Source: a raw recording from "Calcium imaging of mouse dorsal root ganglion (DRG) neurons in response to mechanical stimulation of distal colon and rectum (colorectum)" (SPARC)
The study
The collection was made to characterize how mouse sensory neurons serving the colorectum respond to acidic hypertonic solution and inflammatory soup, and where they lie among the thoracolumbar and lumbosacral dorsal root ganglia (DRG). Mechanical stimuli (distension, mucosal shear) were given first.

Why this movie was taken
It is one of many recordings, not chosen for what it shows and possibly uneventful. It films the S1 DRG of mouse 20200924 (saline group), live ex vivo and still connected to the colorectum. VGLUT2 sensory neurons express GCaMP6f (brighter when calcium rises); widefield. The file name indicates graded colorectal distension, 15 to 60 mmHg; onset times are not recorded. Only a small share of the neurons serve the colon. Left: fluorescence as deposited, reduced in size. Right: the same field, aligned, showing each spot's rise over baseline relative to its surroundings (black none, white 6%), lightly smoothed; it hides field-wide changes, and movement, focus shifts or debris can light it up. One frame in 7 of 1225 was kept (175), so brief events can be missed. No time stamps; scale not recorded.

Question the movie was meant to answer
Does calcium change in any neurons of this ganglion during colorectal distension, and if so where and when?

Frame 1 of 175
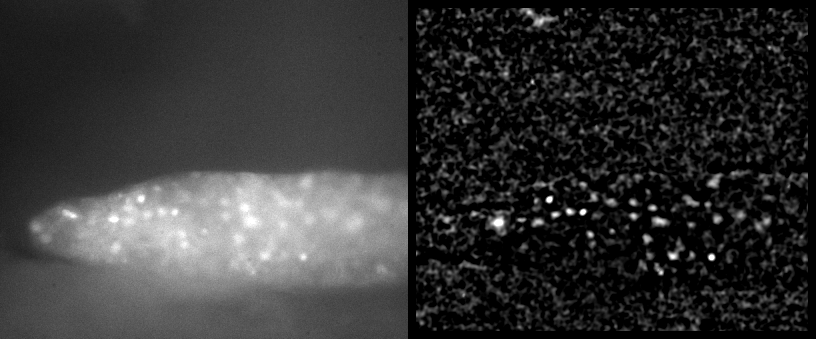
The S1 dorsal root ganglion holds the cell bodies of sensory neurons whose axons run out to pelvic targets and into the spinal cord. Here its pathway to the colorectum is intact. When the gut wall stretches, mechanically gated channels in afferent endings depolarise them, and if threshold is reached, spikes travel toward the cord and can also invade the soma through its stem axon. Voltage-gated channels then admit calcium, which GCaMP6f reports as a rise within a fraction of a second and a slower decay. Distension from 15 to 60 mmHg spans mild filling to noxious stretch, so low- and high-threshold afferents could be recruited at different steps; most somata, serving other targets, should stay quiet.

Now the ganglion appears as a tapered body packed with round somata, some brighter than their neighbours, which may mean higher resting calcium, more GCaMP or a shallower position. Many of these bright somata, in the tapered part and farther along, also sit above baseline together. I would not call that a distension response: pressure is unknown, and bleaching from an initially brighter state would raise bright cells together. Ongoing firing or raised resting calcium is possible in some. Later frames must show whether these signals fade smoothly or individual neurons produce separate transients.

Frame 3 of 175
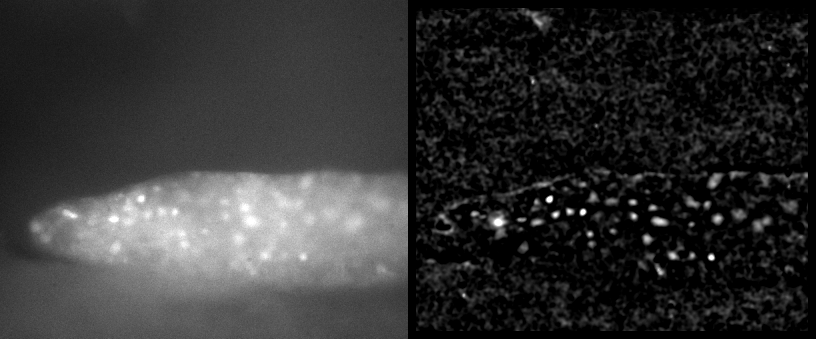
No neuron has produced a separate calcium transient over this interval. The same somata, in the tapered end and farther along, stay above baseline at much the same strength, and I see no clear newcomer or dropout among them. A soma invaded by a short burst of spikes should rise and then decay as pumps and exchangers clear its calcium. A shared, steady elevation fits a slower cause better, though steady firing or raised resting calcium in some cells is still possible.

The ganglion's margin and the outline of its tip now also stand out as thin lines, where no soma would be expected to trace the edge. The tissue has therefore probably sat slightly differently, or at another focus, than in the baseline. That adds displacement to bleaching as a reason for bright, sharp somata to appear raised together, and further weakens a distension reading.

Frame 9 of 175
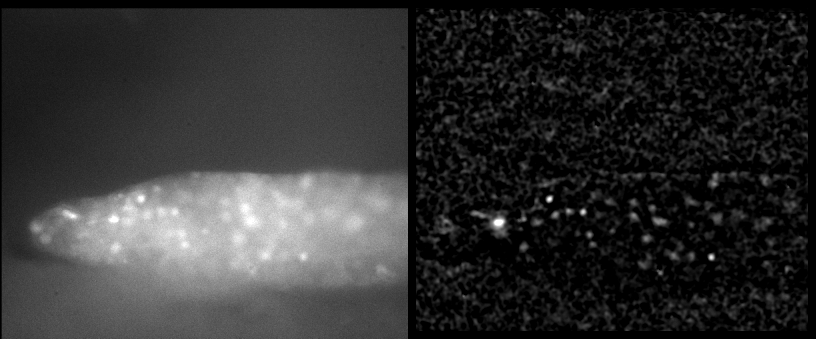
The ganglion is being pulled out of its starting position, and the shared elevation fades with that movement. The shift comes in the last two or three frames and is the first in the recording. Other distension recordings of this ganglion shift at the same frames, and an L5 ganglion from another mouse does so at about the same time, so it probably marks the colorectum filling at the first, lowest pressure step and tugging on the attached nerve. Most raised somata dim together as it happens, while the ganglion's margin and specks outside the tissue, which have no neuronal calcium to lose, fade in step. Displacement therefore explains most of the earlier pattern better than bleaching or ongoing firing; this synchronous decline is not many neurons clearing calcium at once.

One neuron in the tapered part departs from the group: its signal stays strong while its neighbours weaken. It is not among the brightest somata in the raw fluorescence, and its signal has a soft halo, as a deeper cell's might. It could be holding raised calcium through sustained firing, but it was already high before the shift, so no onset is visible and distension cannot be credited.

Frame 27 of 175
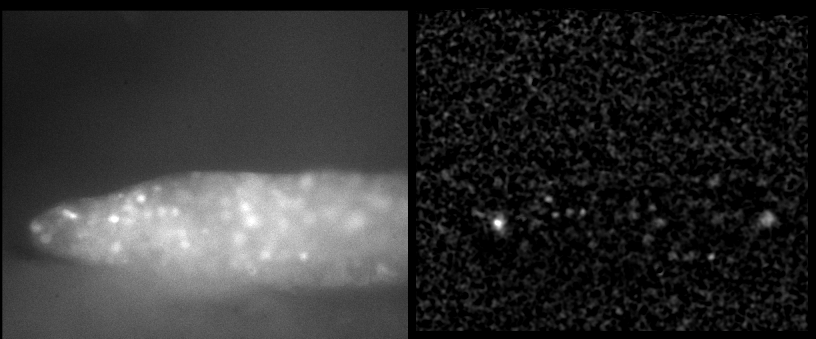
A neuron far from the tapered end switches on as the first inferred pressure step takes hold. A broad, blurred soma that was falling before the shift begins to brighten in the first frame or two, while the ganglion is still completing its movement, is close to its full rise of a few percent by frame 13, and then holds or creeps upward to the end of the interval. A calcium rise is the best reading: repeated spikes invading the soma, with entry balancing clearance at the plateau, as expected of an afferent that keeps firing while the wall is held stretched. Most other somata stay weak or dim further, so the shared movement does not explain it. Its soft outline suggests a deeper cell, and because onset and movement overlap, a local focus change still contributes some doubt. Other work used distension steps of 5 s at 15, 30, 45 and 60 mmHg in this preparation [PMC6513768]; if this is the first, the cell would have a low threshold.

The neuron in the tapered part stays strongly raised, with only a slow loss of strength and halo. That persistence fits sustained firing or high resting calcium that began before the step, but also a lasting local displacement.

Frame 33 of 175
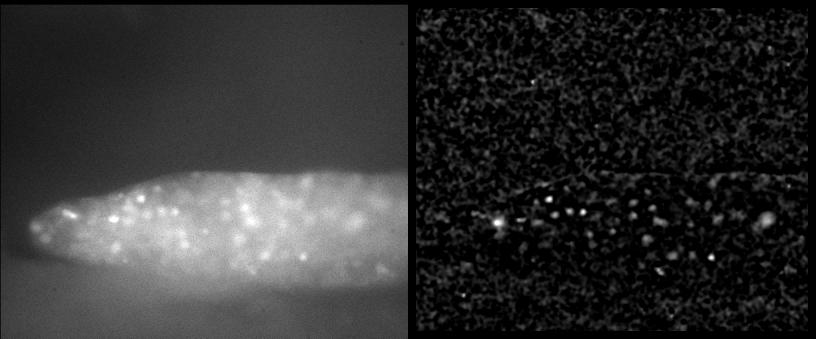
The ganglion slips part of the way back toward where it began, probably as the first pressure step is released, and no further neuron shows a convincing calcium response of its own. Through most of this interval the somata hold still. Over the last two frames many sharp-edged somata rise together, while the ganglion's margin and specks outside the tissue light up in step and the whole field shifts. Spikes in many neurons could not raise signal along a tissue edge, so this is the starting position and focus partly returning. The movement was held for about 24 frames, and repeat distension recordings of this ganglion release at the same frame, which points to the pressure control rather than to drift or handling.

The broad soma far from the tapered end keeps its level before and during the shift. That independence favours sustained calcium, either from continued firing or because clearance has not had time to show. The neuron in the tapered part keeps its core signal, but its halo contracts as its neighbours brighten. Because this coincides with the movement, I would not read it as calcium clearance; displacement evidently affects that cell's apparent signal.

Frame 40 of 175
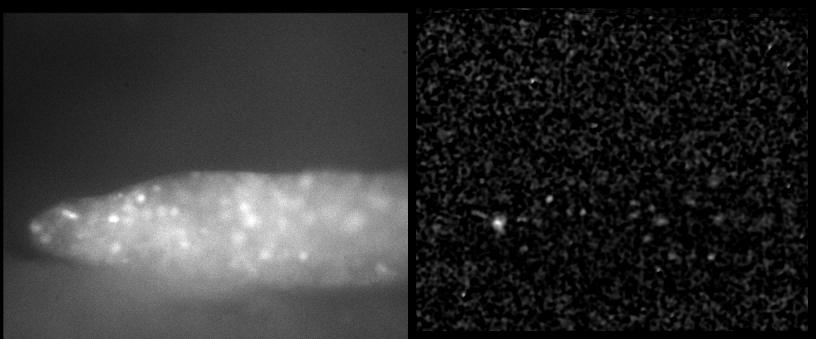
The broad soma far from the tapered end clears its calcium once the first inferred pressure step has ended. It declines steadily over about six frames, falling by half in three or four, while the sharp-edged somata and the ganglion's margin hold their level and the tissue keeps still; little is left before the next movement. If stretch had kept it firing, release would stop calcium entry and let pumps and exchangers restore resting levels. An optical change should have come in one step with the shift, as it did in its neighbours. With an onset at the start of the step and a decay after its end, this is the best candidate for a distension response so far.

The other somata fade together only in the last two frames, abruptly in the final one, as the field jumps and the margin vanishes. The jump carries the ganglion away from its starting position again and farther than before, probably the onset of a second, higher pressure step, and not many neurons falling silent.

The neuron in the tapered part weakens, then partly regains its halo as its neighbours fade. Movement therefore modulates its signal, but the shared displacement does not explain its persistence; sustained high calcium or a local tissue change could.

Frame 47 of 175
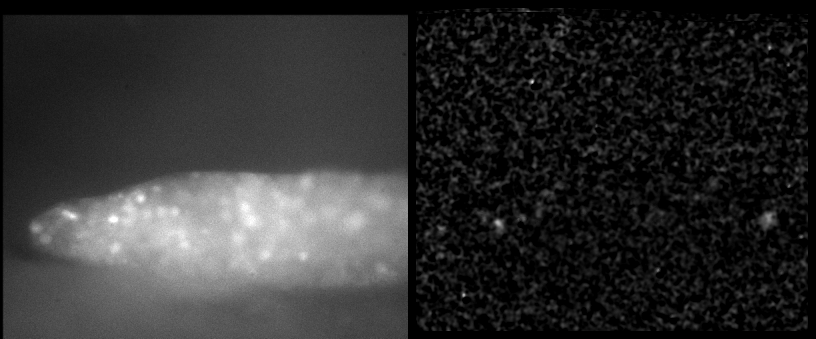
The broad soma far from the tapered end fires up again with the second inferred pressure step. It is still low in the first frame after the ganglion's jump, rises over the next two, and then holds a plateau that softens slightly. Renewed stretch reopening mechanically gated channels in its endings would refill the soma with calcium in this way. The short delay, after the tissue has already settled, argues against simple refocusing, which should be complete with the jump; a deep cell returning toward focus remains a lesser possibility. The other somata fall to near baseline as the ganglion is displaced.

A small, cell-sized spot near the ganglion's lower margin, on the same side of the ganglion as the broad soma, also brightens faintly over the first four or five frames and is gone by the end. It could be a brief burst at step onset, but it is weak enough that I would not rest anything on it alone.

The neuron in the tapered part loses much of its strength and halo over several frames, mostly after the jump. That could be slow calcium clearance as firing wanes, although residual settling is not excluded.

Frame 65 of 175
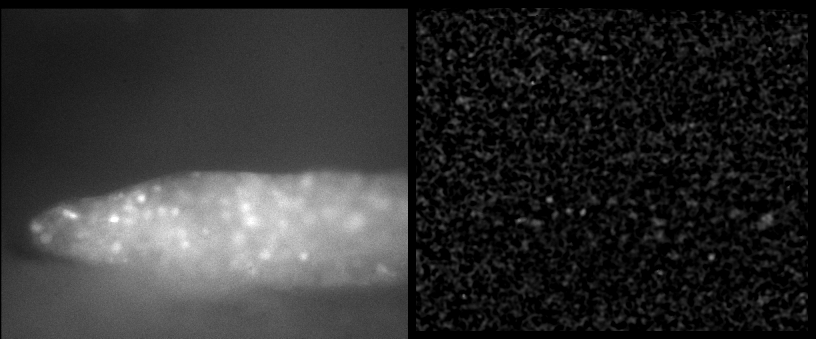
Both raised neurons return to near baseline while the ganglion sits still, as expected when firing wanes under a maintained stretch. The neuron in the tapered part goes first, weakening within three frames and barely above background soon after. The broad soma far from the tapered end holds its plateau a little longer, then fades to nothing clear by about two-thirds of the interval. Their staggered declines, with no field shift, argue against one shared movement. In the broad soma, adaptation of its endings during the second inferred step is a natural cause, though slow local defocus is still possible.

The broad soma then recovers within about three frames and is clear again before the ganglion moves. Since the tissue is at rest and the step is still on, refocusing cannot account for this; a further bout of spikes can. In the last frame the field jumps back toward its starting side, probably the second step being released about 25 frames after it began, and several small, sharp somata rise together. I attribute those to displacement.

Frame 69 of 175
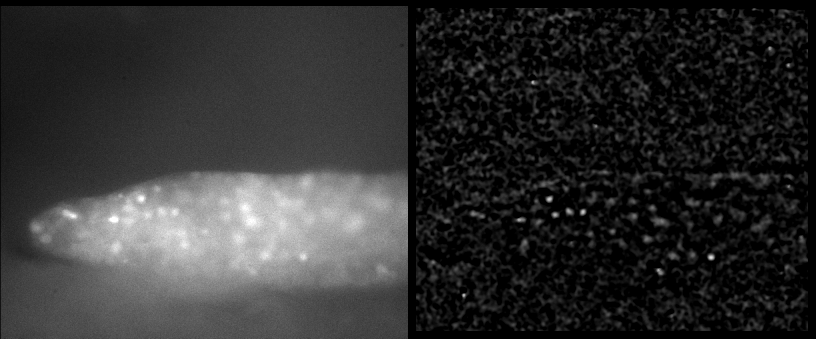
The ganglion is back near its starting side after the second inferred pressure step, and most of what lights up is movement rather than firing. After the release, many sharp somata strengthen together within a frame or two and then hold, while the ganglion's margin and specks outside the tissue, which have no neuronal calcium, appear alongside them. The neuron in the tapered part does not regain its strong, haloed signal.

The broad soma far from the tapered end follows a different course. It declines steadily from the first frame, to less than half by the last, while the sharp somata and margin keep their level. Calcium clearance after the step's end fits well: the same gradual decay followed the first release, and a deep soma going out of focus should have dimmed abruptly with the movement. This is now the second time its fall has trailed a release, which ties the cell more closely to distension, although the pressure itself is inferred from the movement.

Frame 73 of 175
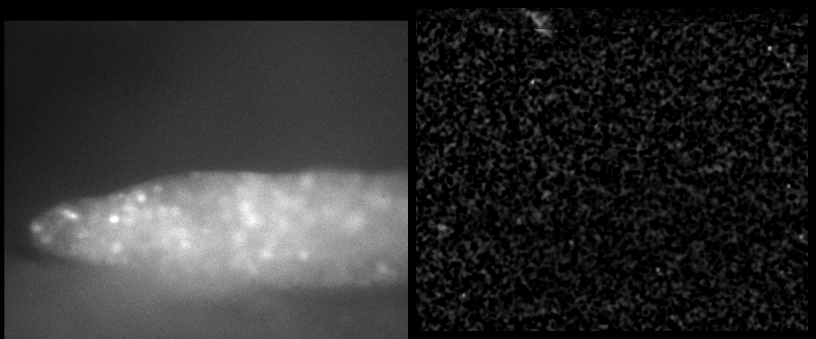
The colorectum is probably being distended a third time, since the ganglion is pulled away from its starting side again, farther than in either earlier step. No neuron yet shows a calcium response of its own. The sharp somata hold their level for about two frames, then weaken together and drop to near background as the field jumps in the last frame, with the ganglion's margin fading alongside them. Independent neurons clearing calcium would be expected to decay at different rates, so this is the tissue moving. A faint new signal at the extreme tip appears only with the jump, as the somata there look crisper in the raw fluorescence, so I would credit focus rather than firing.

The broad soma far from the tapered end completes its decay to baseline over this interval, and the neuron in the tapered part does not recover. Because the broad soma took two or three frames to rise after the earlier step onsets, its absence in this single frame says nothing yet about the new stretch.

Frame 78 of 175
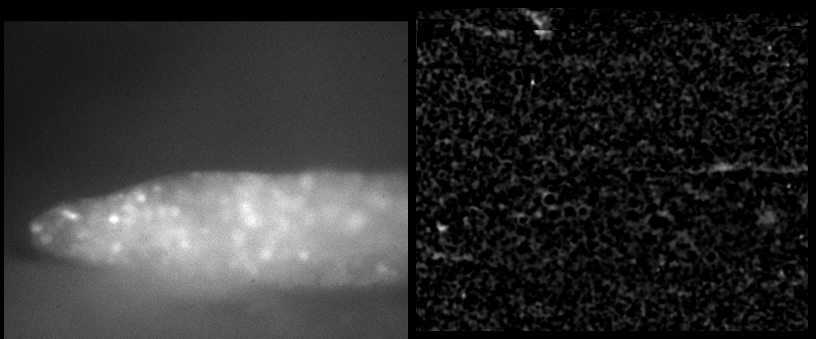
The broad soma far from the tapered end rises again just after the third inferred pressure step, as it did after the first two. It is faint one frame after the ganglion's jump, clear by the next two, then roughly level. One pressure step could both move the tissue and excite the neuron, so their pairing need not be a coincidence. Refocusing in the new position cannot be ruled out from this interval alone, but the signal lags the jump, and its earlier changes while the tissue sat still were not optical.

A small, cell-sized spot near the lower margin also brightens over about three frames and fades by the end while the ganglion is settled. This probably marks a second afferent firing a brief burst at step onset.

Much of the rest looks like defocus. The upper margin lights up and several somata develop faint rims around dark centres, whereas GCaMP6f reporting a calcium rise should brighten the cell body itself. A small spot near the tip strengthens too, probably by the same shift. The neuron in the tapered part does not recover its strong signal.

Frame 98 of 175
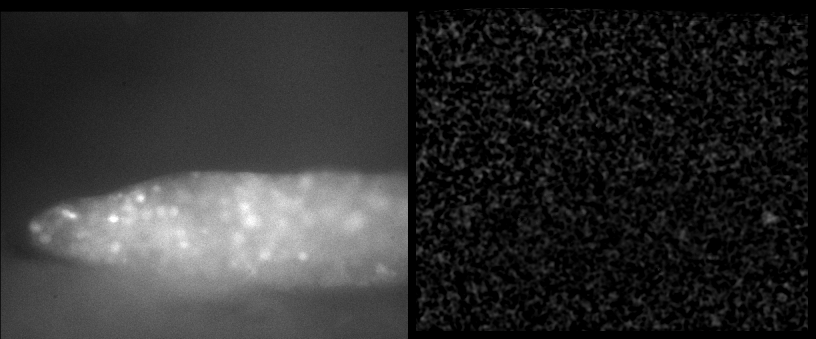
A small neuron near the ganglion's lower margin, far from the tapered end, fires in repeated bursts while the third inferred pressure step is held. Its cell-sized spot brightens briefly around frame 81, then rises over about five frames to its strongest level near frame 88 and is gone three or four frames later, all with the tissue still. Spikes admitting calcium that is then cleared would give this course. In a second distension recording of this ganglion, a spot at the matching tissue position also brightens during the pressure steps, so drifting debris is unlikely and this is probably a colorectal afferent.

The ganglion otherwise holds its position, with the margin, rims and tip spot nearly unchanged, until the last two frames, when it moves back and they fade together. Their constancy and joint loss confirm they were defocus, and the movement probably marks the step's release.

The broad soma stays raised, peaking early and declining slowly, with a short rebound at the release. A slow decline under steady stretch fits adaptation, though the rebound overlaps the movement. The neuron in the tapered part shows nothing convincing.

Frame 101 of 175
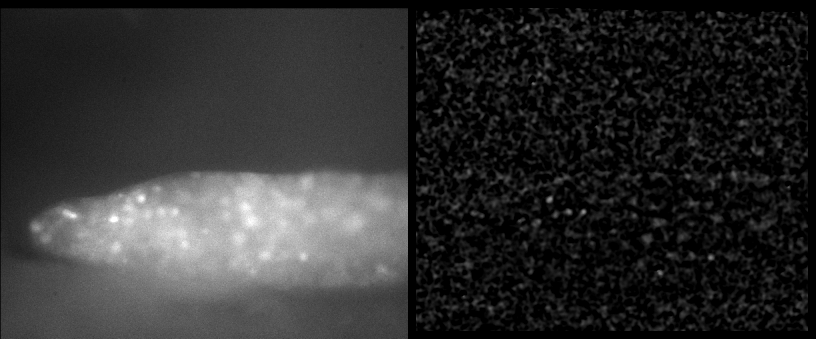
The third inferred pressure step has ended, and the broad soma far from the tapered end is clearing its calcium. It declines over the whole interval, to less than half, the third time its fall has followed a release gradually. A deep soma losing focus would be expected to drop at once with the movement, so clearance after firing stops is the better reading, with some contribution from position still possible.

The ganglion meanwhile completes its return to the place it rests between steps. Several small, sharp somata, at the base of the tapered part and farther along, rise together within a frame or two and then hold almost unchanged. A speck outside the tissue and faint traces of the upper margin join them. Firing afferents would be unlikely to start in such unison, and their calcium would not light up debris, so this is refocusing. The neuron in the tapered part and the small spot by the lower margin show no clear return.

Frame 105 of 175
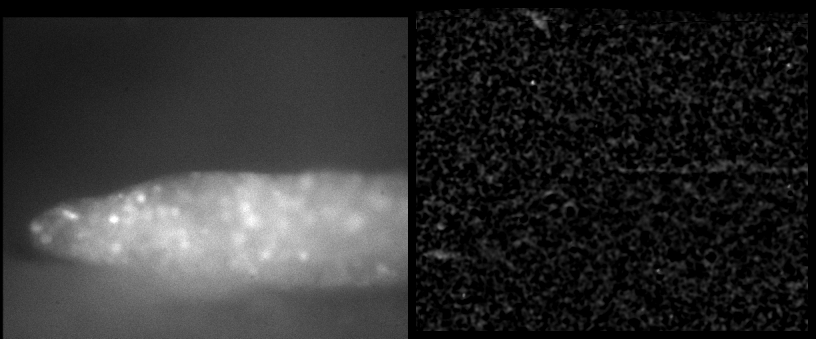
A fourth inferred pressure step is beginning to pull the ganglion away from its resting position, and no neuron yet shows a calcium response of its own. The sharp somata at the base of the tapered part hold their level for about two frames, weaken together in the next, and vanish as the field jumps in the last. The interval between release and this jump, about seven or eight frames, is the same as before the second and third steps, as a timed protocol would give.

Faint rims then appear around dark centres at about the places where some of these somata had been raised. A neuron clearing calcium should dim across its whole body, whereas defocus spreads a soma's light outward into a ring, so this is good evidence that their rise was optical. The upper margin and a spot at the tip also reappear, as expected from displacement.

The broad soma finishes its decline and falls below its surroundings in the last frame as the tissue moves. Because it previously needed two or three frames to respond to a step, its absence says little about its firing.

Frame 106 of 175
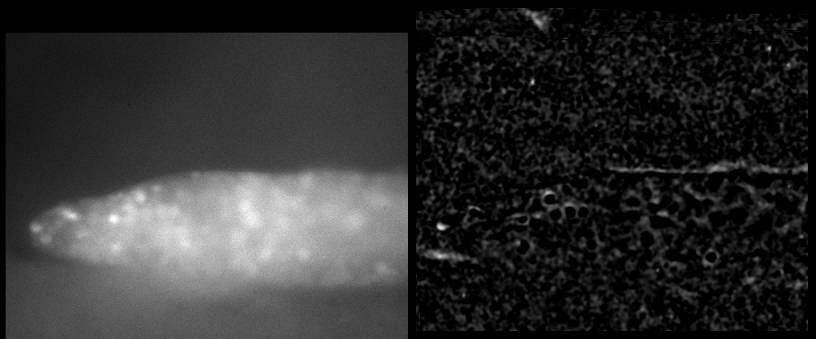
The fourth inferred pressure step pulls the ganglion farther than any before, and most of its neurons go out of focus. Within one frame the faint rims become clear rings around dark centres, at the base of the tapered part and around a lone soma farther along, while the upper margin brightens and the field shifts again. Calcium entering a firing soma should fill the cell body with GCaMP6f signal; here the centres fall as light spreads outward, and the raw somata away from the tip look softer. Simultaneous calcium loss in so many cells is an unlikely alternative. The growing displacement from step to step suits rising pressure.

The small spot near the lower margin begins to brighten in this same frame, as a filled signal rather than a ring. It may be the afferent that fired during the previous step starting again, but one frame of onset during movement is not enough to be sure.

The tip spot strengthens while somata there stay crisp, so the ganglion has probably tilted or changed depth unevenly. No filled signal marks the broad soma far from the tapered end, and at this depth its silence or firing cannot be judged.

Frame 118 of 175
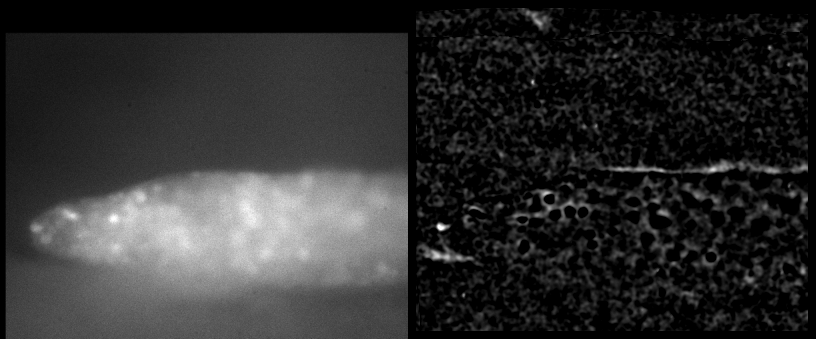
The small neuron near the ganglion's lower margin, far from the tapered end, takes in calcium soon after the fourth inferred pressure step begins. Its cell-sized spot is faint at first, reaches a rise of several percent two frames later, then fades over about six frames. A second, weaker rise starts near frame 116 and is still present at the end. Fast entry during a burst of spikes followed by slower clearance would give the first transient, and renewed firing the second, while the upper margin and rings hold steady, so shared movement does not explain them. The spot lies where the third step's signals appeared. Firing at both step onsets, stronger this time, and a matching response in a second recording of this ganglion make it a probable colorectal afferent; a strong onset with later bursts suggests partial adaptation.

Elsewhere, more somata show as dark centres in a faint network, a gradual change that fits settling at a defocused depth better than widespread calcium loss.

The broad soma shows no filled signal. It may not respond to this step, but the tissue now sits at a different depth, and a deep cell's signal could be lost there.

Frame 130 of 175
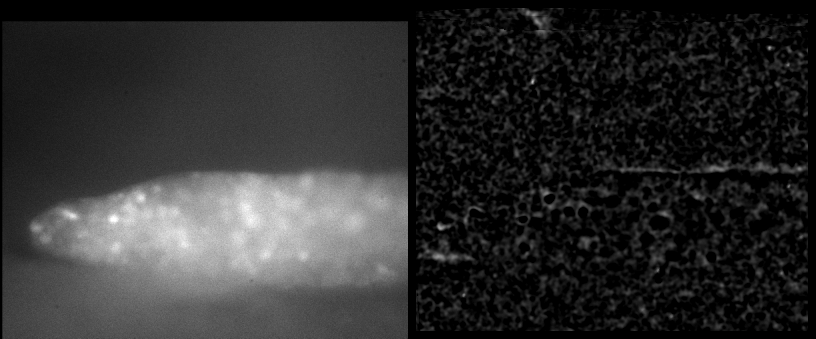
The fourth inferred pressure step ends in the last frames, and the ganglion's somata come back toward focus. Through most of the interval the tissue holds still, and the dark-centred somata, upper margin and tip signal barely change. In the last frame the field jumps back, all of these weaken together, and the raw somata look crisper. Many cells would be unlikely to regain calcium in such unison, and the margin has none to regain, so the one-step reversal marks release and refocusing, with little role for bleaching. The step lasted about as long as the three before it.

The small neuron near the lower margin holds the second rise of its calcium for two or three frames, then fades to background by about frame 123 while the tissue is still and the stretch presumably maintained. Its firing therefore probably adapted before the release.

The broad soma shows no clear filled signal. Some faint dark centres and margin remain, so the ganglion has not finished returning.

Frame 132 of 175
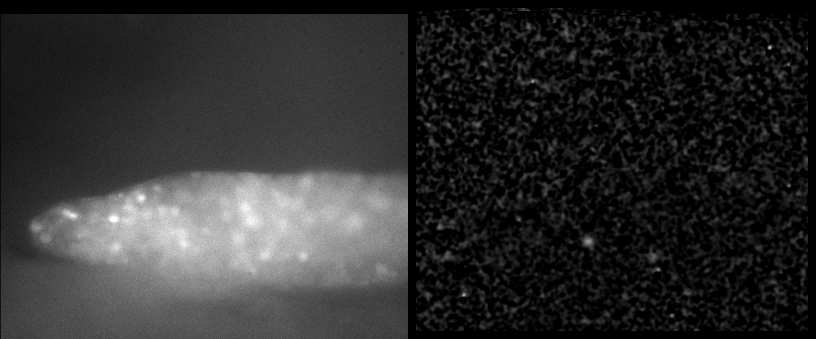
A neuron near the base of the tapered part takes in calcium as the ganglion settles back after the fourth inferred pressure step. Its soma, barely raised at the start, becomes a compact, filled signal with a soft halo within one frame, then holds in the next. Meanwhile the upper margin, tip signal and dark-centred somata fade almost completely. A shift in focus should affect neighbours too, whereas this cell rises as the displacement signals vanish, so spikes invading its soma are the better reading. Yet the onset coincides with the release, so a cell already active during the step could be coming back into focus; firing triggered by the release, or by chance at that moment, would look the same.

It is a different cell from the neuron raised in the tapered part early in the movie, which lay much nearer the tip and stays at baseline. This cell gave no comparable signal during or after the earlier steps.

A weaker, diffuse spot appears alongside it, farther along toward the lower margin, too faint to call firing or to match confidently to an earlier cell.

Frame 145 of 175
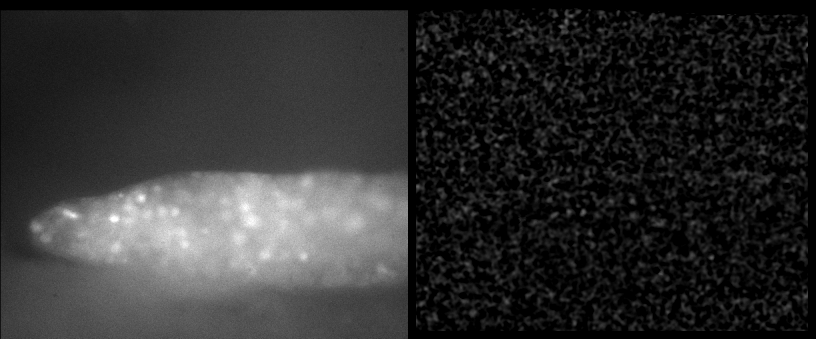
The neuron near the base of the tapered part keeps firing for a while after the last inferred pressure step, then clears its calcium. Its filled signal holds for about four frames, climbs further to a peak near frame 137, and then declines smoothly, by half in about two frames and to background over about seven. The late climb, with the ganglion nearly still, would need a new burst of spikes and cannot be refocusing from the earlier jump; the smooth fall is what pumps and exchangers would produce once firing stops. Neighbouring somata do not follow it, though the ganglion creeps back slightly and specks outside the tissue fade gradually. This is strong evidence for calcium, but it comes after the release, so a direct response to stretch is doubtful; an after-discharge or spontaneous firing would fit.

The diffuse spot farther along toward the lower margin vanishes within about two frames, too briefly to call firing. The broad soma stays quiet. By the end no neuron stands clearly above background; a few faint spots at the base of the tapered part are near flicker.

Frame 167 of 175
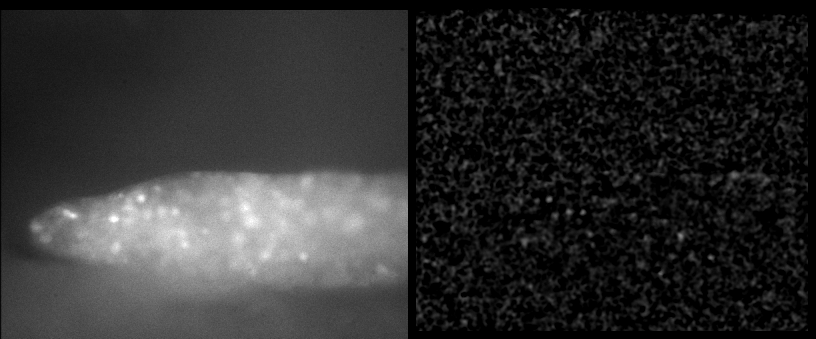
One neuron in the middle of the ganglion, toward its lower side, probably starts firing again well after the last inferred pressure step. Its spot emerges near frame 156, climbs over about eight frames and stays raised to the end, a slow build-up that suits low-rate or gradually increasing firing. The ganglion holds its position, and the rise is larger than at comparable places elsewhere in the tissue, so I would not put it down to flicker. It matches no especially bright soma, but in a second recording of this ganglion a spot at the matching place rises with each pressure step, so it is probably a real neuron and may serve the colorectum. Here its timing, about 26 frames after release, makes after-discharge or spontaneous firing likelier than a response to stretch.

Most other neurons stay quiet. A few small somata at the base of the tapered part creep slightly above baseline. They match sharp, bright cells in the raw fluorescence, and a patch of the upper margin far from the tip brightens as well, so slow drift in depth or position explains them better than firing. The neuron that cleared its signal in the last interval does not recover it.

